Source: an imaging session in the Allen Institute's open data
# Familiar pictures hold down many upper inhibitory cells of visual cortex, by very different amounts

In the primary visual cortex of one trained mouse, more than a third of the inhibitory neurons were more active, as a group, on a blank screen than under any of eight familiar pictures. A flashing picture held them down, to a level that depended on which picture it was. After a stop for water they stayed lower for about five seconds. When the flashes ended after an hour, they rose within a second from near their floor to about the highest level they had reached during the task.

Two thirds of these cells lay within 200 µm of the surface. Among and below them, a larger population responded to each flash in the ordinary way. The session shows how differently the two groups treat the same pictures, stops and rewards.

## The circuit and the mouse

Cortical inhibitory neurons come in several families. Parvalbumin cells inhibit the cell bodies of excitatory neurons, and somatostatin cells inhibit their dendrites. VIP cells mainly inhibit somatostatin cells, which inhibit them in return. Layer 1, just under the surface, has inhibitory cells of its own. More activity in one family can therefore mean less inhibition from another.

This four-month-old female carried the calcium indicator jGCaMP8s in inhibitory neurons of all families, so any family name given to a cell below is an inference. In all, 493 cells were followed about 11 times a second, at eight depths from 42 to 332 µm beneath one patch of cortex 400 µm wide. Activity is given as fluorescence in percent above a cell's baseline, and differences as percentage points.

The mouse was at the last stage of training in a change-detection task. A natural picture appeared for 250 ms every 750 ms, with grey in between, and no flash was ever skipped. Licking 150 to 750 ms after a change of picture earned water. Five minutes of grey screen came before and after the task, and a short film, shown ten times, closed the session.

The mouse was fast and impatient. She ran for 85% of the task, typically at 31 cm/s, and braked about every five seconds, nearly always to lick. She caught 84 of 138 changes, but also licked at 28% of the repeats on which a change was plausible. Early licks postponed the next change, so a block of one picture lasted a median of 18 seconds and once 163 seconds. These long blocks exposed the slow behaviour of the circuit.

## Two rhythms, sorted by depth

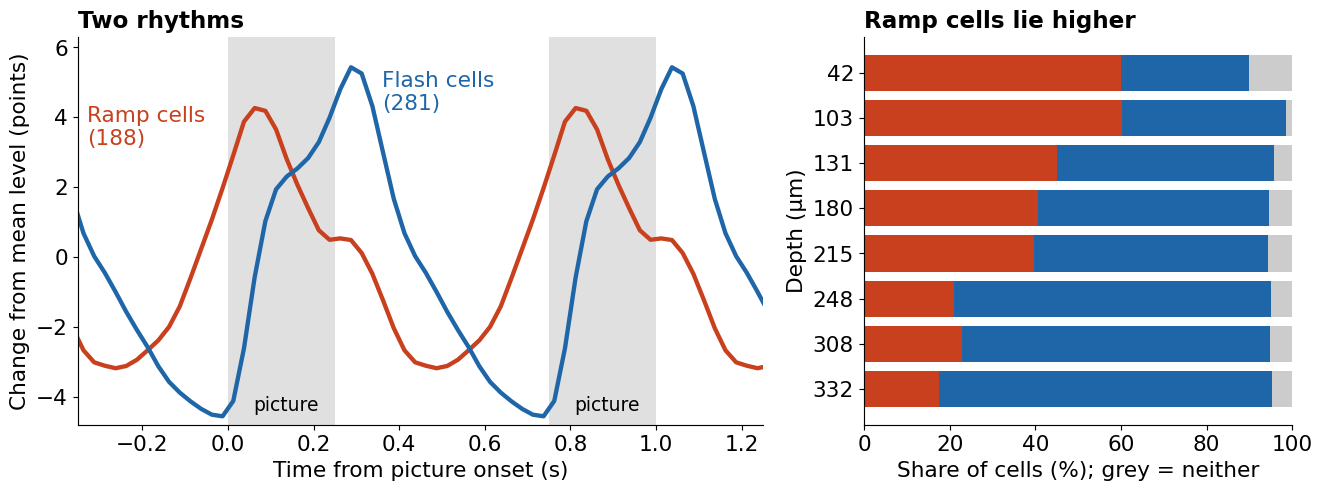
In 188 cells (38%), activity climbed during the last quarter second of grey, peaked roughly 60 ms after the picture appeared, and then fell while the picture was still on. I call these ramp cells. Another 281 (57%), the flash cells, rose only after the picture appeared and peaked at about 290 ms. Both times are uncertain by tens of milliseconds. The groups are two sides of a continuum, but a cell's place on it was highly repeatable (correlation 0.97 between alternate blocks). Ramp cells made up 60% of the two shallowest planes and 20% of the three deepest.

A change of picture excited both groups. The flash cells' response doubled, from 8 to 15 points, and the ramp cells' response grew from 1 to 7. Flash cells responded about equally on rewarded and missed changes, and just as strongly on the 16 changes through which the mouse at first kept running. Their extra response is probably visual, from inputs that the previous picture had not adapted.

Other work suggests who these cells are. In this task, VIP cells ramp up between familiar pictures and are suppressed when one appears (Garrett and colleagues, 2020). Parvalbumin and somatostatin cells that respond to gratings are almost always excited, whereas the VIP, Lamp5 and Sncg families include suppressed cells (Bugeon and colleagues, 2022). Ramp cells are probably VIP cells with some of these superficial neighbours, and flash cells probably include most of the parvalbumin and somatostatin cells.

## The picture sets a level

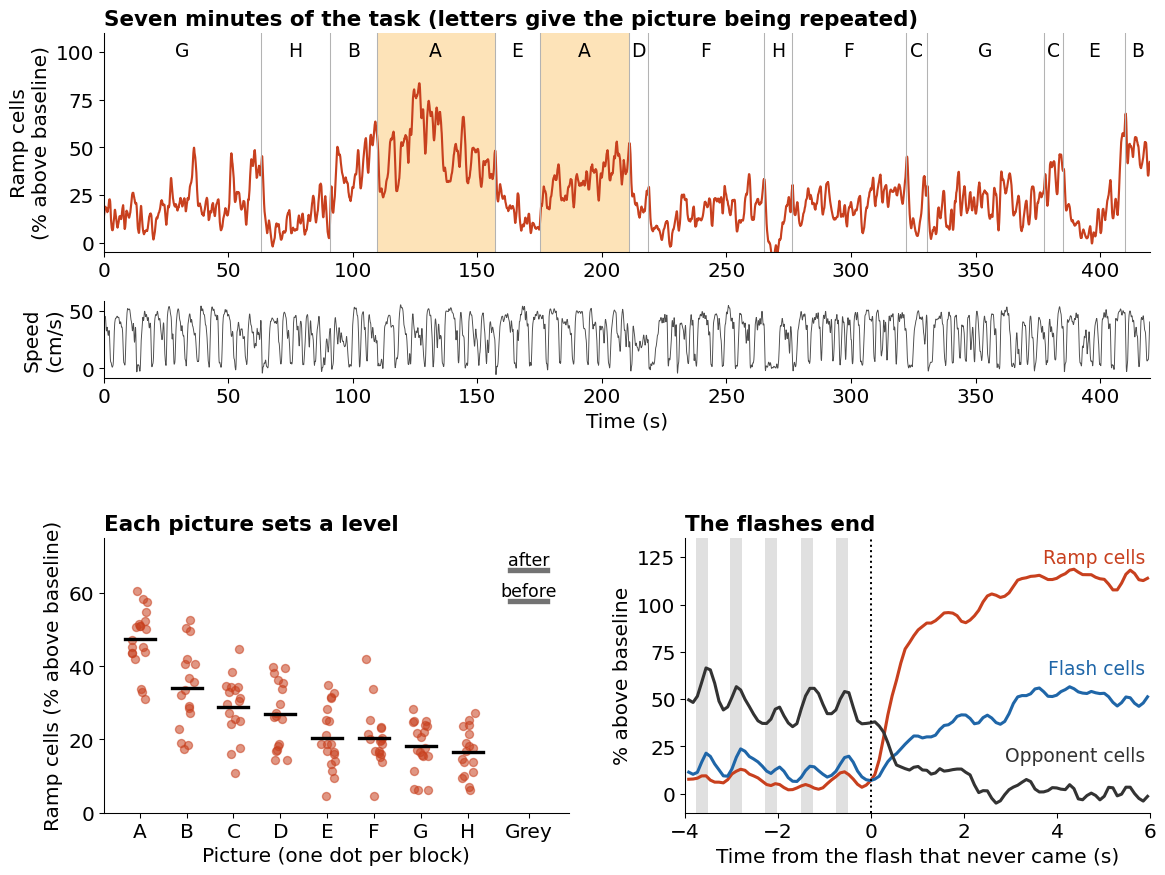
The ramp was only a ripple on something larger. Call the pictures A to H, in order of the activity they allowed. After a block's first three seconds, ramp cells averaged 47% above baseline under A and 16% under H, with E to H indistinguishable. That 31-point difference is four times the rise and fall within one flash cycle, and it was just as large late in the grey gaps. The lowest of the 20 blocks of A lay above the highest of the 17 blocks of H. Firing estimated from the fluorescence differed about twofold.

The strongest suppression slowly wore off. In all 17 long blocks of E to H, ramp cells crept upward, on average from 14% around the tenth second to 26% after half a minute. In five long blocks of A they stayed near 47%. The suppressing input may adapt, or some drive may build while the mouse waits.

Ramp cells largely shared the ranking. Two thirds were most active under A, and the picture preferences of two ramp cells typically correlated at 0.57. Flash cells were much more individual, at 0.13, although 37% of them also had their highest average under A.

Measured behaviour does not explain the levels. The mouse averaged 30 to 33 cm/s under every picture and licked at similar rates. The picture alone predicted 54% of the variation in level among held-out blocks. Speed, licking, brain movement, reward, block length and elapsed time together predicted 15%. The difference between A and H persisted during uninterrupted running (50% against 21%), and it was about three times larger in the cell bodies than in the glow of the surrounding tissue.

The probable mechanism is a shared input whose strength depends on the picture, smoothed over successive flashes by the cells and by the indicator. Pupil size was not available, so an effect of the pictures on the pupil or on arousal remains possible.

## The favourite picture is probably the one that suppresses least

A blank screen, which also meant a break from the task, outdid every picture. Ramp cells reached 58% at the end of the opening grey period and fell to 17% in the first five minutes of the task. They averaged 33% in its last five minutes and settled at 66% in the grey that followed. Three quarters were more active in both grey periods than in the adjoining part of the task, which a steady drift cannot produce. The mouse ran as fast in the closing grey as in the task.

The more a ramp cell favoured A, the more it favoured grey (rank correlation 0.48). To these cells, A seems to be the picture most like no picture at all.

The task ended on one of the most suppressive pictures and showed how quickly the suppression lifts. When the next flash was due, ramp cells stood at 7%. Half a second later they were at 56%, after one second at 87%, and after about four seconds at 116%. None of the roughly 4,800 real flashes was followed by so large a rise. Running held steady near 50 cm/s through the first half second. Flash cells rose too, more slowly and about half as far.

This happened only once, but it resembles the known response of VIP cells to an omitted picture, here in a training session that had no omissions. Because activity stayed high for minutes, and was also high before the task, much of it needs no violated expectation. A steady drive, interrupted by inhibition at every flash, would give both the ramp and the surge. The early overshoot could still contain surprise.

Two observations complicate this account. Not all vision suppressed ramp cells: they averaged 75% during the first showing of the film, above the preceding grey, and 46% thereafter, as under A. Also, picture A was not simply the weakest stimulus. It evoked a small response in flash cells, 6 points, but so did H, which suppressed ramp cells most. Across the eight pictures, the flash cells' response did not predict the ramp cells' level (correlation −0.07), and their sustained level moved in the same direction as the ramp cells' (0.8, over a range of only 9 points). Whatever holds ramp cells down is probably more specific than the summed activity of their inhibitory neighbours.

## A small group moves the other way

With picture and speed held constant, 91% of all cells tended to rise and fall with the ramp population. Only 26 cells, 5% of the total, reliably did the reverse (median correlation −0.31). Of these opponent cells, 22 were flash cells and 18 lay below 200 µm. They responded strongly to flashes, by 12 points against 8 for flash cells as a whole.

The opponents were identified during the task alone, yet they also opposed the ramp cells outside it. Of the 26, 23 were quieter in both grey periods, and none was more active in both. When the flashes ended, they fell as the ramp cells surged.

Somatostatin cells are the natural guess. They and VIP cells inhibit each other and prefer opposite ends of the contrast range (Millman and colleagues, 2020). The evidence here is partial, however. The opponents' negative correlation and their abrupt fall when the flashes ended appear only once the surrounding glow is subtracted, although their lower level on grey is present either way. They also mirrored the ranking of pictures only weakly (−0.30), so they are unlikely to be the whole source of the picture levels.

## After water, ramp cells stay low

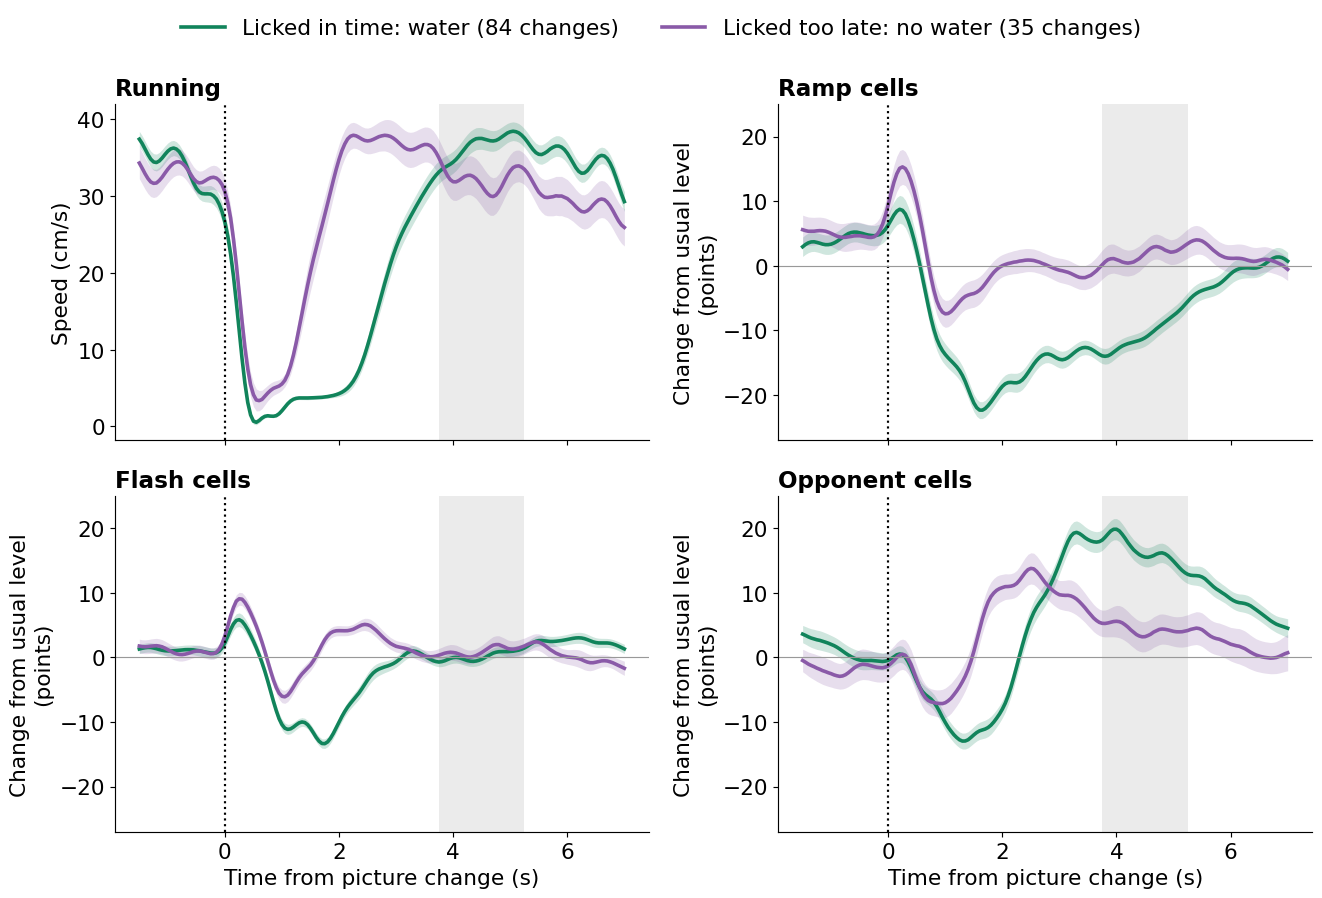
The mouse supplied a useful comparison by often being slightly slow. On 35 of her 54 misses she licked just too late, at a median of 0.80 seconds against 0.58 on rewarded changes. Both kinds of trial contained a new picture, a stop and a lick, but only one contained water.

While she drank, both populations fell, the ramp cells to 22 points below their usual level for that picture. She was running again about 2.8 seconds after the change, and the flash cells recovered with her. The ramp cells did not. Between 3.75 and 5.25 seconds (the grey band), they were still 12 points lower than after a late lick, although she was now running slightly faster, 37 against 32 cm/s. Nine in ten ramp cells differed in this direction, while flash cells differed on average by less than one point. Recovery took until about six seconds.

The lingering dip belonged mainly to the upper layers. It was 16 points in ramp cells above 200 µm and 3 points in those below. Opponent cells overshot when running resumed, and did so more after water, peaking at 20 points against 14, as expected of cells chosen for opposing the ramp cells.

Rewarded stops were about a second longer, and longer stops left ramp cells lower even without water. One to two seconds after running resumed, ramp cells were 9 points down following the shortest rewarded stops and 2 points down following the longest unrewarded ones. Allowing fully for stop length leaves an uncertain 5 points or so, about half the dip. Nor can the water be separated from the licking and swallowing that came with it.

The direction is unexpected if these are VIP cells. Reward excites most VIP cells across the cortex in mice that are beginning to learn a sound discrimination (Szadai and colleagues, 2022). In this practised, running mouse, the ramp population showed no such burst. My guess is that pausing to drink briefly lowers a drive related to seeking, perhaps carried by acetylcholine, and that the drive returns more slowly than the running does.

## Running lifts most cells, and few prefer stillness

At face value, running excited 61% of the cells and suppressed 25%. Most of that second group is probably an illusion. The brain appears to have shifted whenever the mouse braked, brightening some cells and dimming others in abrupt steps that lacked the slow tail of a calcium signal. A cell's rapid flicker during steady running, a sign of its sensitivity to movement, predicted its apparent response to a stop (rank correlation 0.85).

Among the third of cells least sensitive to movement, 79% were more active during running and only 6% were less active. The median gain was 9 points in ramp cells and 6 in flash cells, well below the 31 points that separated the pictures. These cells also kept the picture levels and the dip after water at full size. A broad increase agrees with the finding that running raises activity in VIP, somatostatin and parvalbumin cells alike during visual stimulation (Pakan and colleagues, 2016). Stillness here, though, nearly always meant a pause of about a second to lick.

Ramp cells also climbed about 6 points in the two seconds before an unrewarded stop, which looks like a decision forming. Yet their activity did not improve a prediction of the next stop made from speed, picture and time spent running. Nor did their level before a change distinguish hits from misses. They seem to follow the cycle of running and licking, with no sign that they time it.

## Preferences last the hour

Activity depended on the picture in 96% of cells. A cell's preferences in the first and second halves of the task correlated at a median of 0.86, close to the 0.91 between interleaved blocks, which shows how much noise alone costs. The favourite picture stayed the same in 67% of cells, against 72% for interleaved blocks and 24% between unrelated cells. In only two cells did early and late preferences correlate negatively. Most apparent changes of favourite were therefore noise, with a little slow drift on top.

Ramp cells kept individual preferences beneath their shared ranking. With that ranking removed, early and late preferences still correlated at 0.63. The ramp population identified the picture on 98% of single flashes in held-out blocks, and an equal number of flash cells on more than 99%, where chance is 12.5%. Each cell probably draws on its own fixed sample of picture-selective inputs, in addition to the common one.

## Three unusual cells in layer 1

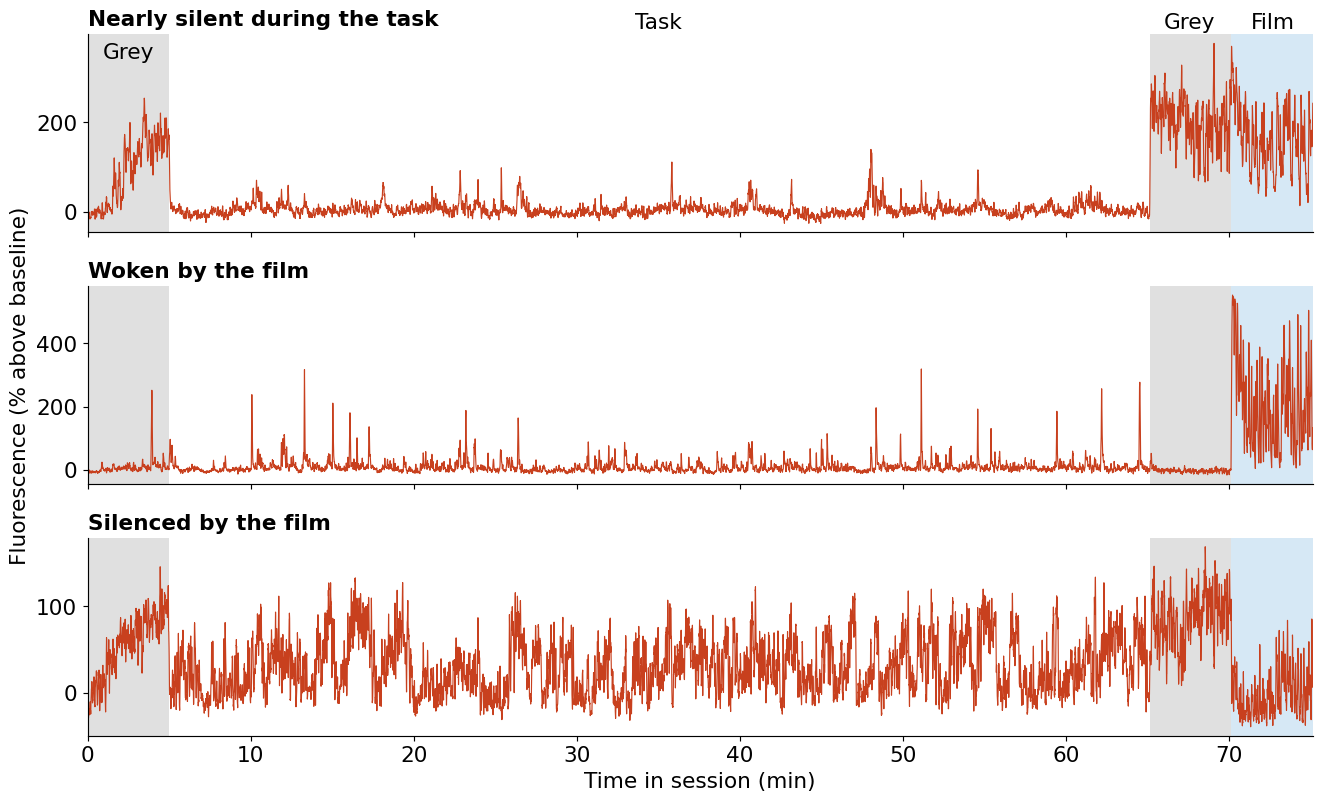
The shallowest plane held 8% of the cells but about half of the 12 whose activity came most in rare, large bursts. It also held the three cells shown here, chosen as extremes. All three counted as ramp cells, and they lay within 280 µm of one another.

The first was almost silent through the hour of the task, averaging 5%, but reached 156% and 194% in the two grey periods and 148% in the film. Continuous natural scenes left it active, while repeated flashes shut it off. The second was quiet both on grey and in the task, apart from isolated bursts, then averaged 183% in the film and followed its content from one showing to the next. The third had the most reliable ramp of any cell. It exceeded 80% on grey and dropped to baseline for the film. The surrounding tissue changed by no more than 8% across these periods.

In auditory cortex, somatostatin cells tightly control the sensory responses of layer 1 interneurons (Abs and colleagues, 2018). Different balances between such inhibition and visual excitation could produce these three patterns, but that is a guess. The cells do show that a common rhythm in the task can hide opposite responses to other kinds of vision.

## What this suggests

In this mouse, the deeper inhibitory cells mostly reported each flash, each with its own preferences. Many upper cells carried a slower, shared signal that was high on a blank screen, lowered more by some pictures than by others, and lowered again after a stop for water. If they are mostly VIP cells, then inhibition of excitatory dendrites should be loosest when the scene offers little, and tightest just after the animal has been paid. Layer 1 cells that inhibit those dendrites directly would have the opposite effect. One session without excitatory cells, molecular identities or unfamiliar pictures cannot settle that, or show that familiarity matters. It does predict that the opponent cells will prove to contain somatostatin, and that the cells with the lasting dip after water will belong to the VIP or layer 1 families.

